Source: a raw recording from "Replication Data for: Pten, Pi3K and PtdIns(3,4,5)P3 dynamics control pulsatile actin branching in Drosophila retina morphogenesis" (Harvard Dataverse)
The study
The authors film living Drosophila retinas by confocal microscopy to study Pi3K, Pten, the lipid PIP3 and the actin cytoskeleton during eye morphogenesis. Pi3K makes PIP3 and Pten removes it. The collection compares wild-type eyes with several mutant and overexpression conditions, using various reporters.

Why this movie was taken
It is one of several wild-type recordings of a Pi3K subunit together with F-actin. Green: ubi-Pi3K21B::GFP (Pi3K regulatory subunit). Magenta: GMR-driven Lifeact::Ruby (F-actin). Overlap is white; channel identity is inferred. The retina is seen face-on (pupal, inferred; exact age not recorded). In general, each ommatidium has four cone cells inside two primary pigment cells, surrounded by lattice cells and bristles. Single panel, 0.133 µm per pixel, 60 frames one minute apart (0 to 59 min), the first 60 of the acquisition. No stimulus is recorded. Stacks were z-aligned, smoothed and projected, so depth is lost and events shorter than a minute can be missed. The eye is curved and the slab thin: dark edges, changes in visible area or fading can reflect focus drift or bleaching, and sudden whole-field jumps are probably stage, focus or animal movement.

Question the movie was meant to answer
Where are the Pi3K subunit and F-actin in the wild-type retina, and do their levels or distribution change over time, and if so, how are the changes related?

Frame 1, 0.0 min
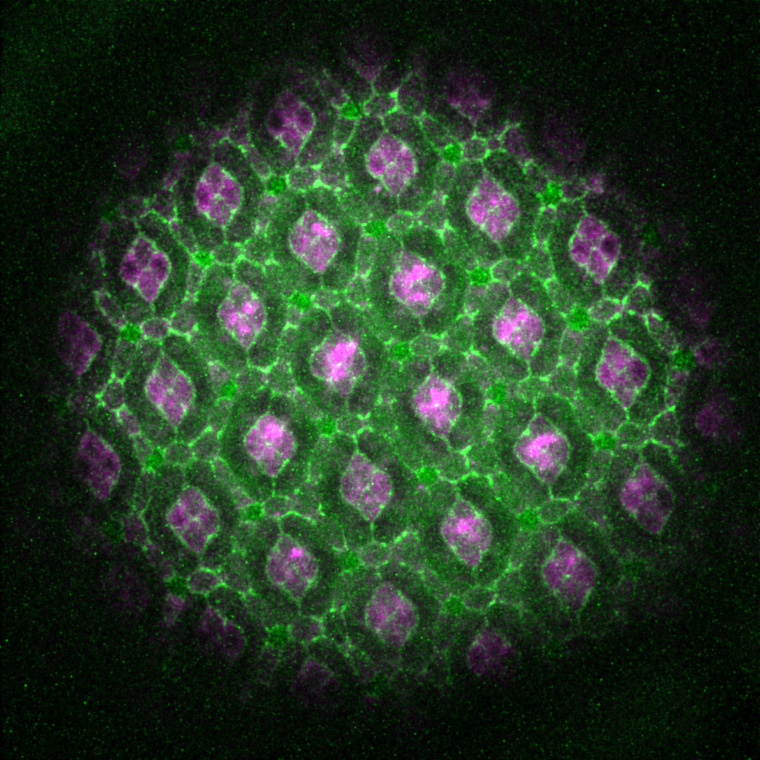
The pupal retina is an epithelium of repeating ommatidia whose cells must hold and adjust their contacts as the lens-bearing lattice is shaped. Four cone cells sit in the middle of each unit, two primary pigment cells wrap them, and narrow lattice cells and bristle groups are shared between neighbours. The regulatory subunit Pi3K21B holds the catalytic subunit and brings it to activated, tyrosine-phosphorylated partners at the membrane, where Pi3K makes PIP3. In other cells PIP3 can promote branched actin through Rac activators. Lattice-cell contacts in this tissue are known to contract and grow, and medial-apical actomyosin pulses in lattice cells [PMC12848579], so the movie asks whether Pi3K and F-actin vary there together.

The mosaic is already assembled, with cone quartets enclosed and lattice cells in place. Pi3K21B lines lattice-cell and cone-cell borders, unevenly, with short brighter stretches and vertices, over a diffuse cytoplasmic pool; bristle groups carry it as compact patches that have almost no Lifeact, so a strong Pi3K21B pool does not by itself mean strong visible F-actin. This shows where the subunit is, not how much PIP3 it makes. Lifeact is strongest within the cone-cell clusters and much weaker in the lattice. Its brightest patches lie in central ommatidia, where the slab probably cuts the curved eye deeper, perhaps reaching photoreceptor actin, so that gradient need not be a difference between cells.

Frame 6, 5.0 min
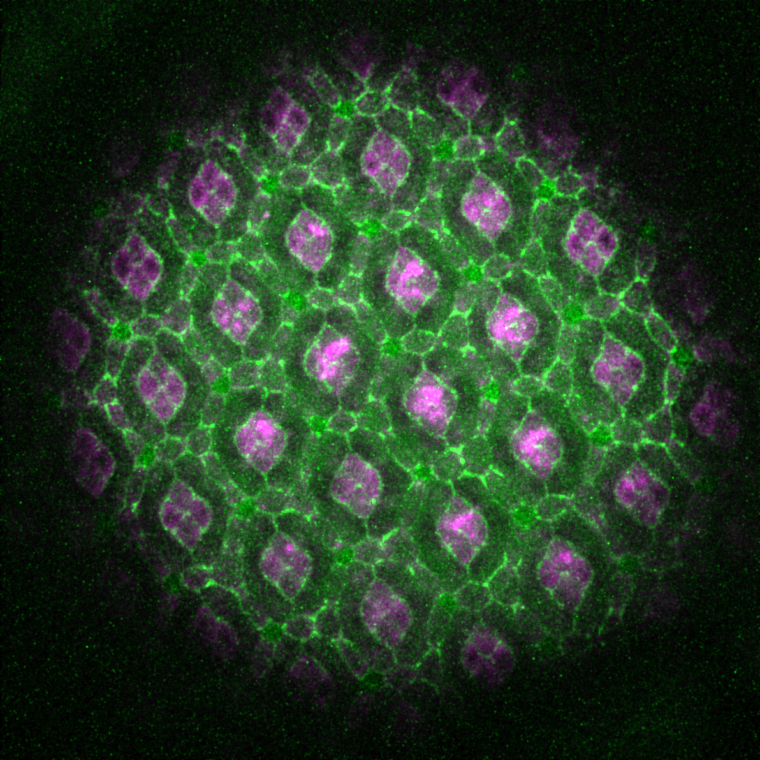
The epithelium keeps its architecture over these five minutes. Each cone quartet stays enclosed by its primary pigment cells, the bristle groups keep their compact Pi3K21B patches, and I see no convincing exchange of lattice-cell neighbours. Pi3K21B also stays on the same network of cell borders, so its junctional pool is maintained even though its short bright stretches and vertices vary from minute to minute. Individual subunits probably exchange between membrane and cytoplasm, but that variation could equally be small contact adjustments or focus, and it shows no steady direction.

Some peripheral lattice cells are outlined more crisply by 5 min. Because this comes with a slight shift of the whole eye, a changed optical section explains it better than fresh recruitment. The strongest Lifeact patches persist in the same central ommatidia, with modest changes in shape, consistent with a stable or deeper actin structure. Lattice Lifeact remains too faint beside them to tell whether F-actin follows Pi3K21B at individual contacts.

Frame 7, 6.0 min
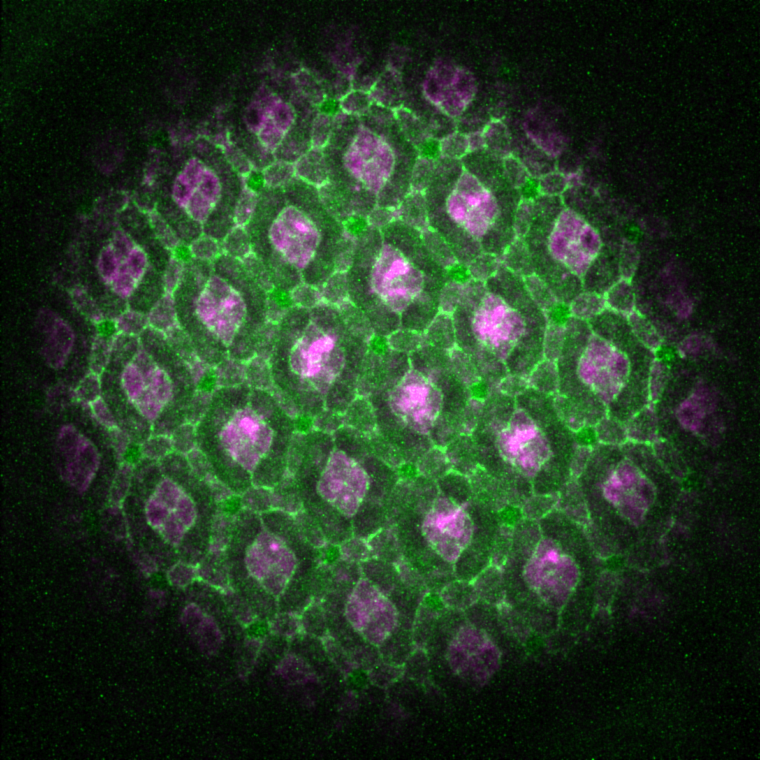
The retina moves sideways as one sheet in this minute, by a small fraction of an ommatidium's width, while its cells keep the same neighbours. Cone quartets, primary pigment cells, lattice cells and bristle groups all shift together in the same direction. Junctional remodelling would instead change individual contacts, so this is probably movement of the animal or stage.

Lifeact looks brighter or broader in several central ommatidia at once, while a cone quartet at the edge becomes easier to resolve. A slightly deeper or tilted section explains both better than simultaneous actin assembly, and it strengthens the earlier suspicion that the brightest patches are actin below the cone-cell surface. Pi3K21B remains on the lattice and cone-cell borders and in the bristle patches. Its short bright stretches and vertices differ again, but with the section changing in the same minute, they cannot be read as recruitment or loss, or matched to lattice F-actin.

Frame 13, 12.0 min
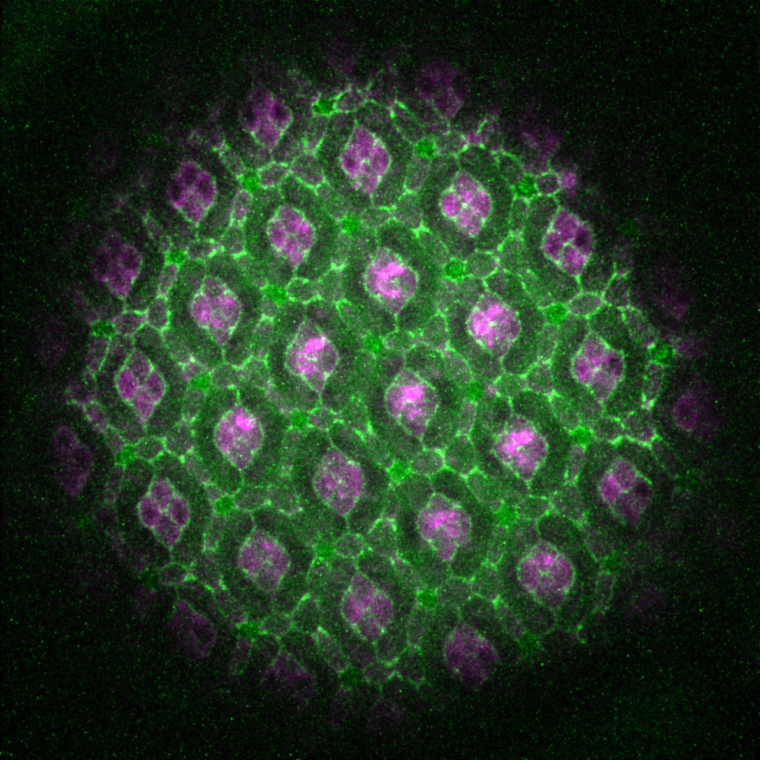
The lattice cells keep their neighbours and their Pi3K21B-lined borders over these six minutes, so the junctional pool holds while its details shift. One lattice vertex between upper ommatidia becomes a bright star of Pi3K21B by about 9 min and stays so through 12 min. This outlasts the usual flicker; a short contact drawing together, or local recruitment, could explain it, but Lifeact shows no clear matching rise there.

At the retina's upper edge, a compact Lifeact patch emerges beside a small lattice cell around 9 min and is stronger at 12 min, without an equal gain in Pi3K21B. It may be actin assembling at the apical surface of a lattice cell, but the slab may simply have reached that surface.

Outer ommatidia fade while several inner cone quartets resolve better and some of their bright Lifeact patches shrink. A slightly shallower section of the curved eye explains this better than actin loss, and again places those patches below the cone-cell surface.

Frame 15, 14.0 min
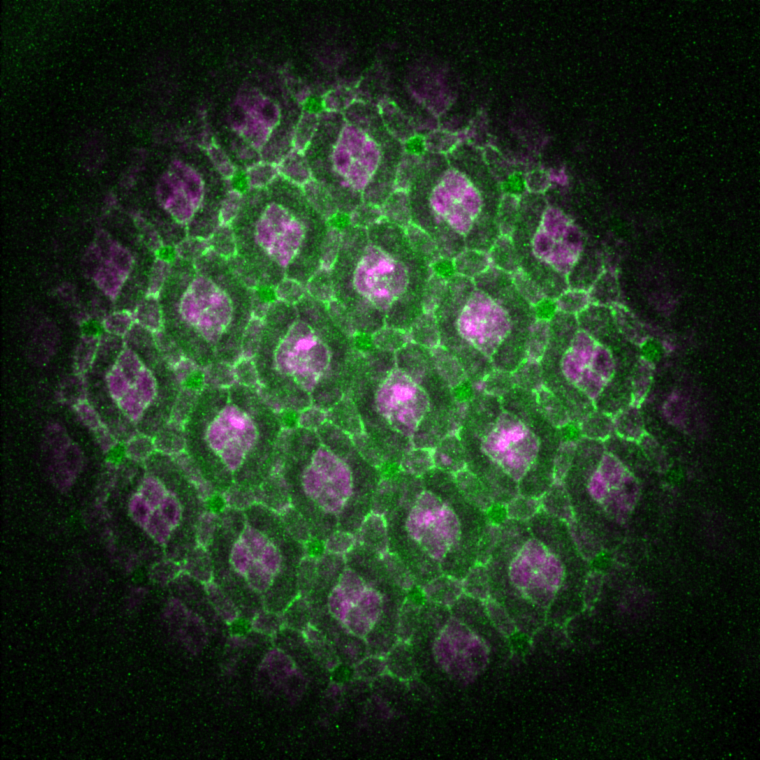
The lattice cells keep their neighbours while Pi3K21B redistributes among their vertices. The bright star noted between upper ommatidia thins by 13 min and at 14 min is only a short, ordinary bright stretch, so that accumulation lasted about five minutes. Meanwhile another lattice vertex, below a central ommatidium, brightens at 13 min and broadens by 14 min. This rise and fall at different vertices fits local, reversible recruitment or brief contact shortening that gathers membrane; the frames cannot separate these.

A small Lifeact spot becomes distinct inside the lattice cell beside the newly bright vertex at 13 min and persists, fainter, at 14 min. It may be a pulse of apical actin, but one pairing does not show that Pi3K drives it, and the spot lies in the cell rather than on the enriched contact. The patch beside a bristle group and the one at the upper edge also persist without matching Pi3K21B gains.

The whole sheet also shifts sideways between 13 and 14 min, so small intensity changes remain uncertain.

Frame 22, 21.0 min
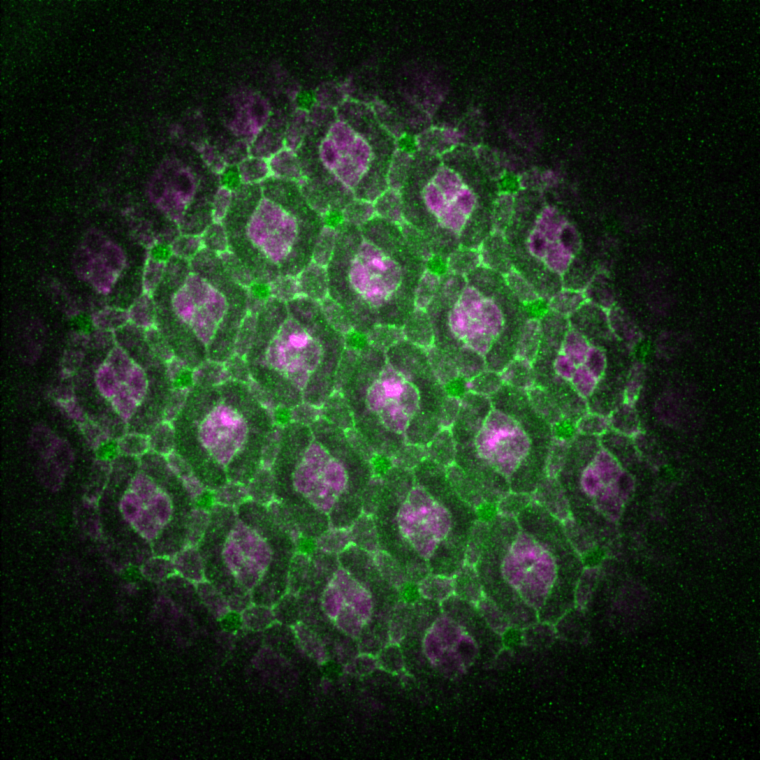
The lattice cells keep their neighbours, while Pi3K21B again concentrates at one vertex. Between upper ommatidia, a short bright contact seen at 14 min thickens into a star by about 18 min and stays bright through 21 min. Lifeact at the vertex itself is high through the same minutes, mostly about 1.5 to 1.8 times its surroundings against about 1.2 at the start of the movie, and it had already risen by about 8 min, before Pi3K21B peaked. The two flanking lattice cells show no Lifeact rise of their own. Actin assembled early at the vertex could draw in or support Pi3K21B, but membrane gathered at a short contact would raise both signals too; one site cannot give the order of cause.

Elsewhere the two signals do not rise together. The Lifeact patch at the upper edge fades after about 16 min, and the small spot inside the lattice cell is no longer distinct by 21 min, so it was brief.

The retina also drifts sideways and several peripheral ommatidia dim as outer cone cells resolve more sharply. A shallower or tilted section probably explains this, and may account for the edge patch fading. The central Lifeact patches persist.

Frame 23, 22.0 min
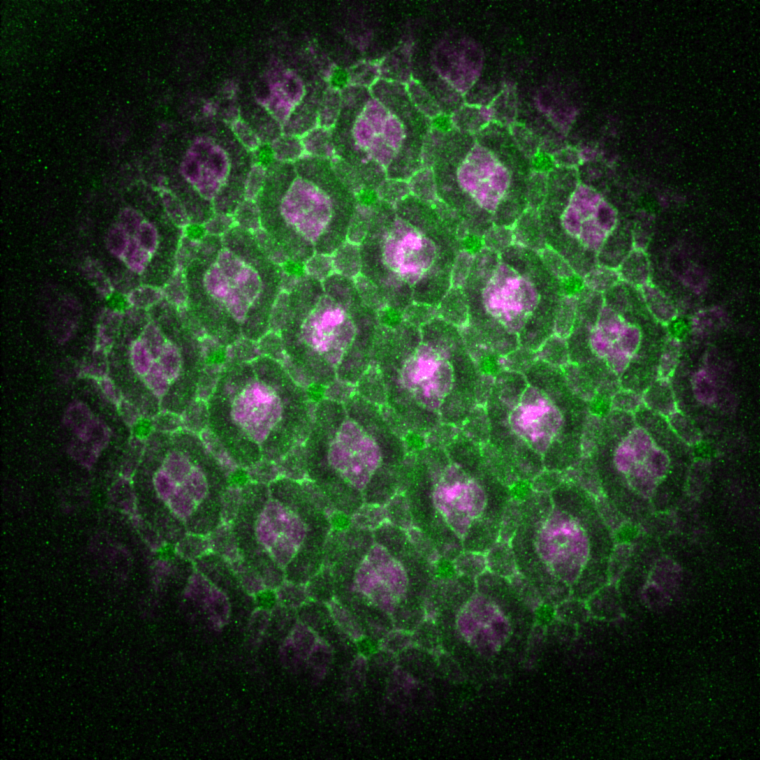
The retina moves abruptly as one sheet, by well over a third of the spacing between ommatidia, while cone quartets, primary pigment cells, lattice cells and bristle groups keep their arrangement. A displacement this large and uniform within a minute is not tissue flow or junctional remodelling. It undoes most of the sideways drift built up since the start, so re-centring and refocusing by the operator is a likely cause, although animal movement remains possible.

Lifeact brightens and spreads inside several central cone clusters at once, while more cone quartets and lattice outlines come into view around the rim. Central lattice cells show almost no Lifeact gain in the same minute. A deeper section of the curved eye explains this pattern, and again suggests that the brightest Lifeact is actin beneath the cone-cell surface. It should not be read as a burst of assembly, since Pi3K21B shows no comparable rise on the surrounding borders.

Pi3K21B keeps lining lattice and cone borders and filling the bristle patches. The star between upper ommatidia looks thinner, but the changed section prevents calling that loss. A small Lifeact spot beside a bristle group travels with its neighbours, so it is probably a real cell-associated structure.

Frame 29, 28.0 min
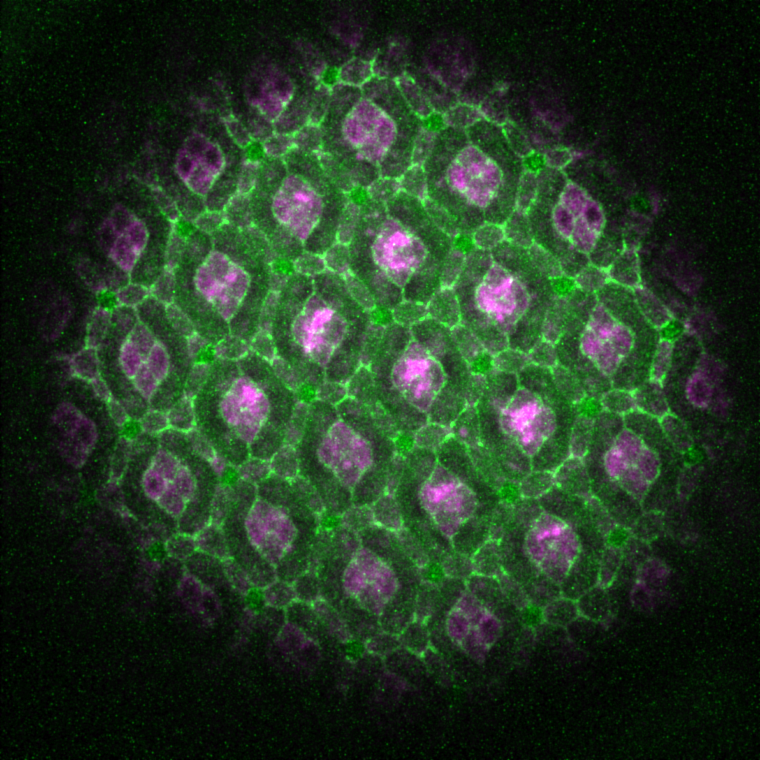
The lattice cells keep their neighbours and their Pi3K21B-lined borders after the abrupt jump, so that displacement left no visible rearrangement of the epithelium. The retina now drifts only slowly, as one sheet. Pi3K21B keeps varying among short contacts and vertices, while the bristle patches keep their place. Between two upper-right ommatidia, a small lattice cell becomes a more open, rounded outline by 28 min. Its apical surface may have relaxed and widened, but a slight change of section could also reveal it better.

A small Lifeact spot becomes discernible in the lattice just below a central ommatidium by 27 to 28 min. It lies in the same lattice cell that carried a spot at 13 to 14 min, so this cell probably forms apical actin accumulations repeatedly. The spot is faint, sits inside the cell rather than on a contact, and no clearly matching Pi3K21B rise accompanies it. Larger Lifeact patches persist within the central cone clusters and change shape; some gain while a lower one weakens. Local actin turnover is possible, though a shifting cut through deeper actin is at least as likely. Neither signal shows a steady trend across the lattice.

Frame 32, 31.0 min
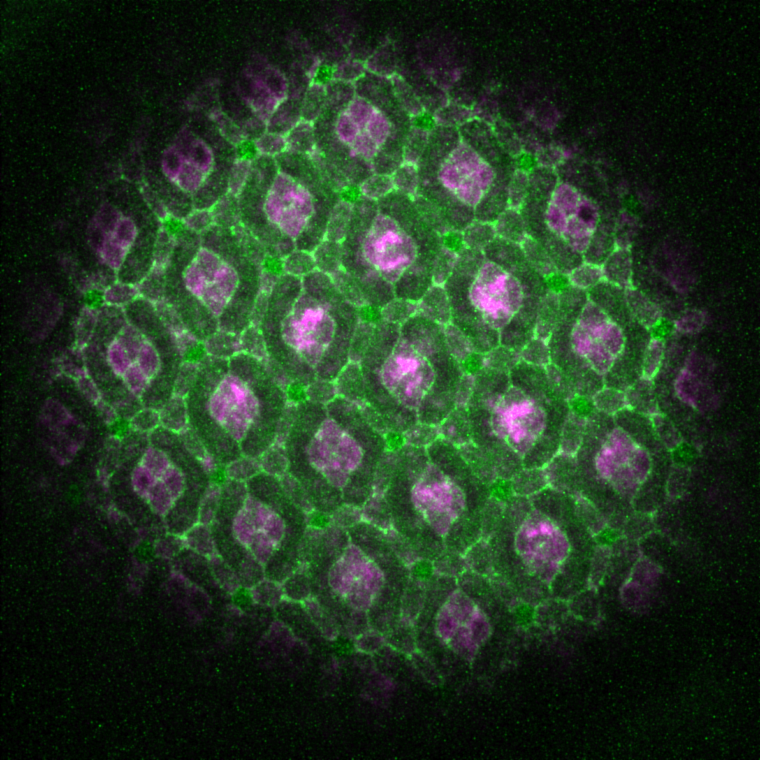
The lattice cells keep their neighbours while Pi3K21B continues to move among short contacts and vertices. At the top of a small lattice cell between central ommatidia, one vertex brightens by 30 min and is still bright at 31 min. Local recruitment or a brief contact shortening that gathers membrane could each produce this, and the flanking cells show no clear Lifeact gain.

The faint Lifeact spot below a central ommatidium, noted at 28 min, is hard to see at 29 min, distinct again at 30 min and weaker at 31 min. At 30 min a short bright stretch of Pi3K21B lies right beside it, so the two signals are close neighbours there, but a single site with flickering intensity cannot show which comes first.

Several upper and outer cone quartets resolve more sharply by 31 min as their bright Lifeact patches shrink, while the whole retina shifts sideways. A slightly shallower or tilted section explains this better than actin loss; the central patches persist.

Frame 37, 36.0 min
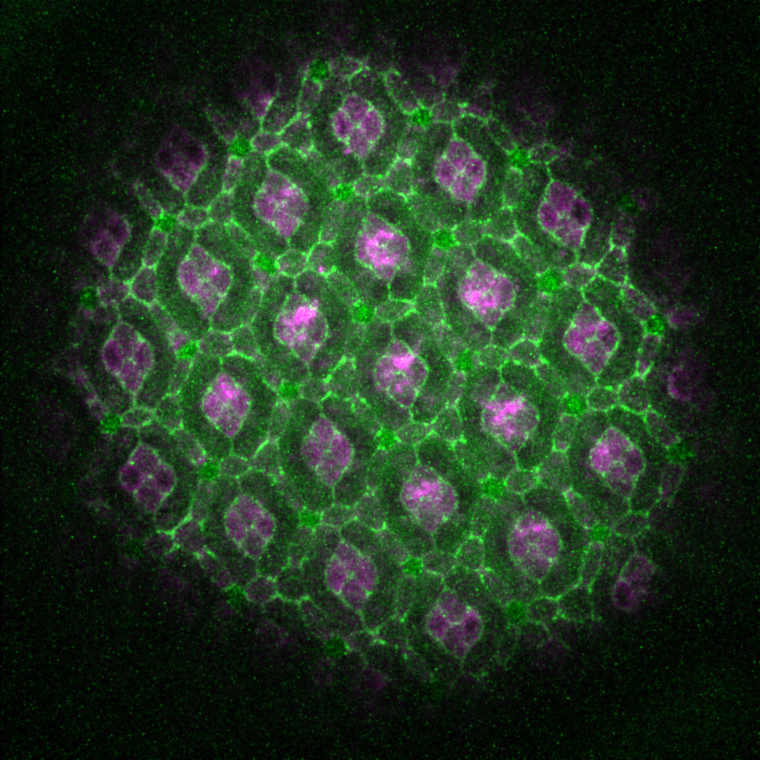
The lattice cells keep their neighbours while some bright stretches of Pi3K21B change place and others hold. The vertex above the small lattice cell between central ommatidia, bright at 30 to 31 min, is less prominent by 36 min. An oblique lattice contact beside a lower central ommatidium instead stays bright along its whole length throughout, as it has since about 20 min, without a matching steady rise in Lifeact. Pi3K21B held along an entire contact for a quarter of an hour is harder to explain as flicker or as membrane gathered by shortening, so a sustained local pool is likely, although a folded or steeply tilted border would look similar.

A compact Lifeact spot appears in the lattice cell between two upper central ommatidia at 34 min and remains, varying in strength, through 36 min while shifting within the cell. It is probably a local actin accumulation; Pi3K21B lines the neighbouring borders but is not raised at the spot. The earlier spot below a central ommatidium is no longer distinct, so it was transient.

Central Lifeact patches shrink as more cone quartets resolve and rim ommatidia fade, again suggesting a shallower section; some bleaching cannot be excluded.

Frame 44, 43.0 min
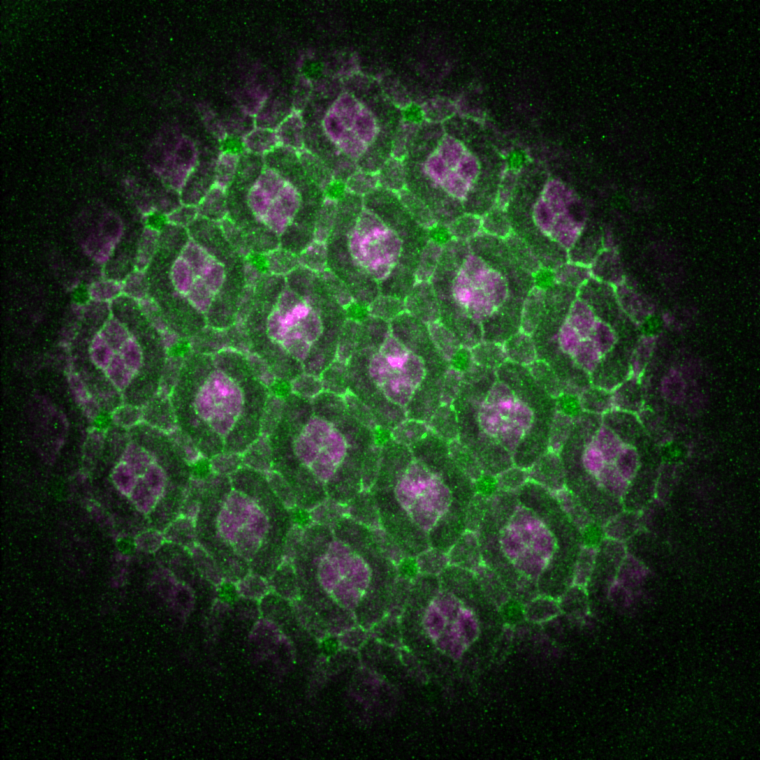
Beside the right-hand rim, one lattice contact holds unusually strong Pi3K21B. It runs from the inner corner of a small lattice cell, between its neighbour and a primary pigment cell; it is already thick at 36 min, strongest around 39 to 42 min and still bright at 43 min. Lifeact on the same contact is also raised through most of this time and drops at 43 min. The small cell stays open: its outline is no smaller at 43 than at 36 min, although its outer wall fades around 41 to 42 min as the curved rim leaves the section. Apical narrowing is therefore not supported here; local recruitment, or a folded border that stacks membrane and cortex, would fit both signals. I cannot confirm a neighbour exchange.

On the far side of the retina, Lifeact strengthens where an elongated lattice cell abuts a bristle group, reaching about three times its surroundings at 39 min. Pi3K21B at that place climbs unevenly over the same minutes and is about half again its surroundings by 42 to 43 min, as Lifeact begins to fall. Actin seems to come first at this one site, which cannot establish cause.

A changing section is likely, because neighbouring pigment-cell and lattice outlines sharpen while many Lifeact patches shrink and their cone quartets resolve. A few central clusters still keep compact, bright cores, consistent with deeper actin cut more narrowly. The Lifeact spot between upper central ommatidia weakens to small points that shift within the same cell at 40 to 43 min, while Pi3K21B in the bristle patches persists.

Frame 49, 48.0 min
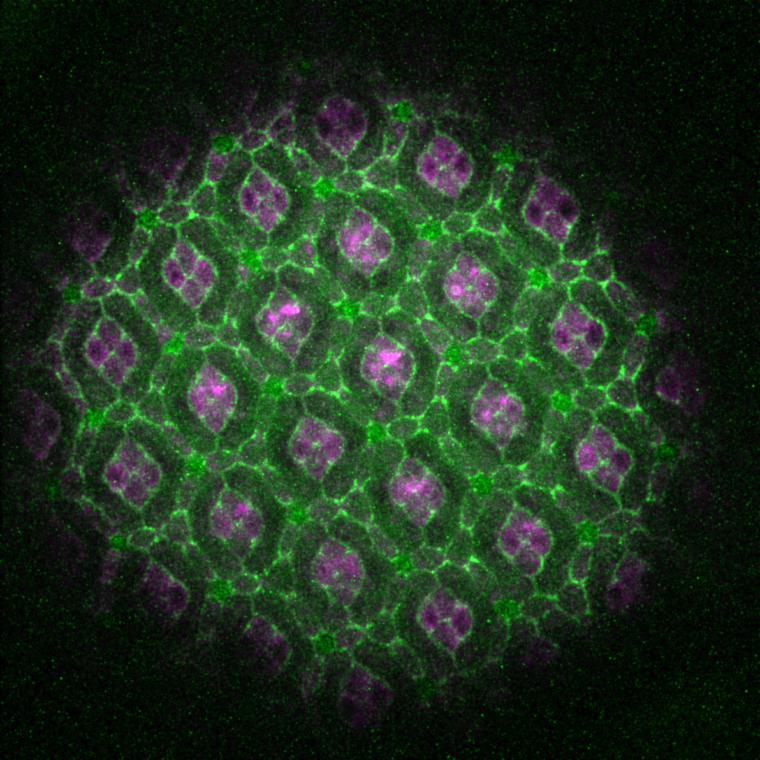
The thick Pi3K21B contact beside the right-hand rim thins steadily, from about one and a half times its surroundings at 43 min to barely above them by 48 min. As it thins, the two lattice cells next to it, which had met almost at a point, come to share a short, clear border by 47 to 48 min. The small rim cell itself is about 15 per cent smaller than before, so it has not opened. Lengthening of one contact while the neighbouring enriched one disperses fits local contact remodelling, but the tilted rim limits confidence. A little below, another lattice cell shows a clearer outline.

Between two upper-right ommatidia, Pi3K21B builds into a bright star around 45 to 47 min and begins to thin by 48 min. This is the same vertex that held the star at 18 to 21 min, so it enriches repeatedly; Lifeact there shows no evident pulse this time. Where the elongated lattice cell abuts a bristle group, Lifeact fades while Pi3K21B stays raised. Small Lifeact points keep appearing at shifting places within one lattice cell between upper central ommatidia, as expected for repeated apical or vesicle-associated actin.

The upper rim ommatidium dims as cone clusters at the lower rim become clearer, so the eye has probably tilted or moved through the slab; bleaching alone would not brighten one side. Central Lifeact patches persist but change shape, one breaking into discrete spots, which actin turnover or a shifting cut could explain.

